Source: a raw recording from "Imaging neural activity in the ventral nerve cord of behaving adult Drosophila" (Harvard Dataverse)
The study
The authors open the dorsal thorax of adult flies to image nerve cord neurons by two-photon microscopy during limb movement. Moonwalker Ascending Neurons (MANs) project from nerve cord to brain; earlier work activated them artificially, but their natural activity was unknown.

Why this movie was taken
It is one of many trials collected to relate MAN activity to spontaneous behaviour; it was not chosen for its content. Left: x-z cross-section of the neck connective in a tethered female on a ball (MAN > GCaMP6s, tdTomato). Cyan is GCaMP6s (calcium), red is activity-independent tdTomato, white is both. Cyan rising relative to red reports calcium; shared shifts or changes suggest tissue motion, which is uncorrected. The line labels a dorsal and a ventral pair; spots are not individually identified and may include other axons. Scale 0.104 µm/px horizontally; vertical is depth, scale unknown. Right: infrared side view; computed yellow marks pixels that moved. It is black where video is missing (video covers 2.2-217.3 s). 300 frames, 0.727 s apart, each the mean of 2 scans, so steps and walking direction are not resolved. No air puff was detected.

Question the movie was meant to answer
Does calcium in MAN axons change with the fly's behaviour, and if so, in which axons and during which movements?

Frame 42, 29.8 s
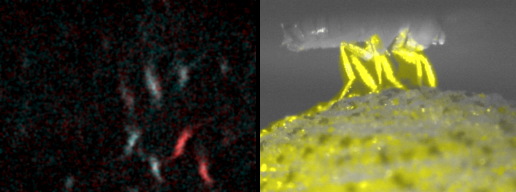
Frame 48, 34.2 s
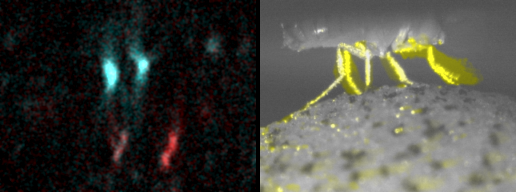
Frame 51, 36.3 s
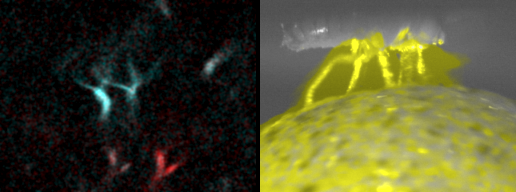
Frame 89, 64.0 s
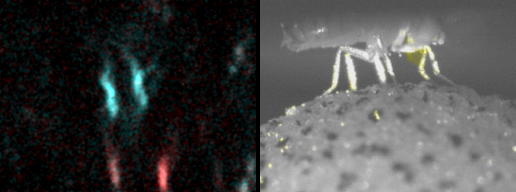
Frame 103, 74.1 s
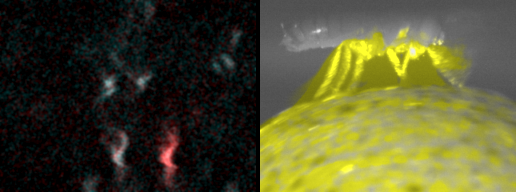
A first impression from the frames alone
The two copies of one axon within a single frame differ in GCaMP:tdTomato, suggesting the surge begins between two successive scans as the connective jumps. Seen: at 29.8 and 55.2 s the connective jumped sideways between the two averaged scans, so each upper axon appears twice. The copies on one side lean toward tdTomato and those on the other toward GCaMP, in the same spatial order both times. At 29.8 s the doubled low axons show no comparable difference between copies, which argues against a simple position effect. Inference: the upper-pair rise is abrupt, within about one scan, and nearly coincides with a mechanical jolt of the neck or thorax. The jolt and the firing may share a cause, such as a bracing contraction, or the axons may be driven by it. Caveats: the middle profile mixes both axons, averaging hides which copy came first, and at 117.7 s the copies do not line up neatly between pairs.

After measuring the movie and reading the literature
One averaged frame catches fly neurons switching on
When a fly's nerve cord jumps between two scans that are later averaged, each nerve fibre appears twice in one image, and at some activity onsets one copy shows less calcium than the other, so the image seems to have caught the neuron part-way through its rise.

What could not be tested comes first: the single scans behind each averaged frame are not available, so the order of the two copies is inferred. And the proposed link between tissue jolt and calcium surge came out against generality: large jumps coincide with 7 of 16 onsets here (p=0.003) but with 0 of 9, 0 of 11 and 2 of 16 in three other flies.

What is seen: the upper axons, which behave like dorsal MANs, switch on in steps and decay over many frames. When the connective moves between the two averaged scans, each axon is drawn twice. At frame 42 the outer copies read 0.74 and 1.16, between about 0.24 and 1.9 in the frames around it; at 77 they read 1.00 and 2.12, from about 0.5 before to 2.1 after. Frame 163 is too overlapped to separate. Frame 299, missed by the first reader, shows four separate profiles with the order reversed: left copies high, right copies low.

How often: copies differ beyond the 90th percentile of doubled controls in 3 of 10 resolved onset frames here and 4 of 7 in three other flies. Most onset frames do not show it. Controls are not perfectly flat (6 of 43 beyond 0.6 log2), none of the other flies reaches p<0.05 by the automatic fit, and frame 299 passes narrowly; the clear hand-measured frames carry the case, notably fly 3 frame 136 (1.13 vs 0.52; 1.08 vs 0.55) and fly 1 frame 259.

Averaging produces the doubling: without it there would be two ordinary images. Averaging does not by itself make copies unequal in calcium; a change between scans does, or a location effect, which the reversal makes unlikely. Display values, smoothing and fixed contrast limit the precision of ratios.

The wording "within about one scan" is too strong. At 42, 77 and 299 the lower copy already exceeds the preceding frame, so the rise spans more than one scan; the scan interval is itself uncertain, since Methods give 6-9 Hz.

Cause is untested. The source paper ties dMAN events to all six legs pushing on the ball, and a later paper confirms that MANs encode pushing. A push could move the cord and accompany the surge, but my ball-height measure failed. A jolt is not needed in the doubling measure used: 7 of 16 onsets here and 27 of 36 elsewhere had none in the onset frame or the one before.

What remains new is small: a few averaged frames that catch an onset between scans. The biology is in the source paper.

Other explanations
Position or depth artefact: about 7%. For: some steady doubled frames differ by up to 0.85 log2, low right axon differs at 77. Against: order reverses at 299 and in fly 3, low axons flat at 299 and nearly so at 42.

Mixing of different axons: explains the middle profiles at 42 and 77, not 299 or fly 3 frame 136, where all four are resolved. About 3%.

Jolt drives the axons: about 5%. Against: 7 of 16 events here had no doubling in the onset frame or the one before, and 27 of 36 in the other flies; large low-state jumps at 8, 11, 16, 27, 33, 114 had no surge. The doubling measure misses motion that is not a clear two-position jump.

Jolt association peculiar to this fly, or chance: about 50%. For: 0 of 9, 0 of 11, 2 of 16 elsewhere. Against: p=0.003 here. An earlier onset list gave p=0.12 (upper pair) and 0.003 (lower pair).

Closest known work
PMC6197219 (opened): nearest known. Same dataset and neurons; dMAN events tied to leg pushing. Left as new: only that some averaged frames catch an onset between two scans, plus an unreplicated jolt association in one trial.

PMC10076225 (opened, passages): MANs encode pushing and backward walking more prominently, forward walking more weakly. No onset-jolt timing in passages read.

PMC11446846 (opened, passages): ascending Brake neurons that halt stepping and stiffen legs; related to the bracing idea, different cell type.

PMC6201912 (not opened, abstract only): motion within raster scans warps frames and can persist in averages; retinal imaging.

PMC12214772 (not opened, abstract only): motion confounds fluorescence in two-photon imaging of moving animals.

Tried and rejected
Pixel heterogeneity index: dominated by noise in dim frames; did not single out onsets. Widest-blob pairs: contaminated by low axons and other spots. Low-axon spread: no onset effect (p=0.23), insensitive to doubling. Ball-edge height: unreliable. Unfiltered two-copy fits: bad outliers of -3 to -5 log2, hence strict filters. The earlier 10 of 16 vs 7 of 46 jolt test used overlapping frames and is superseded by the event test in a check.

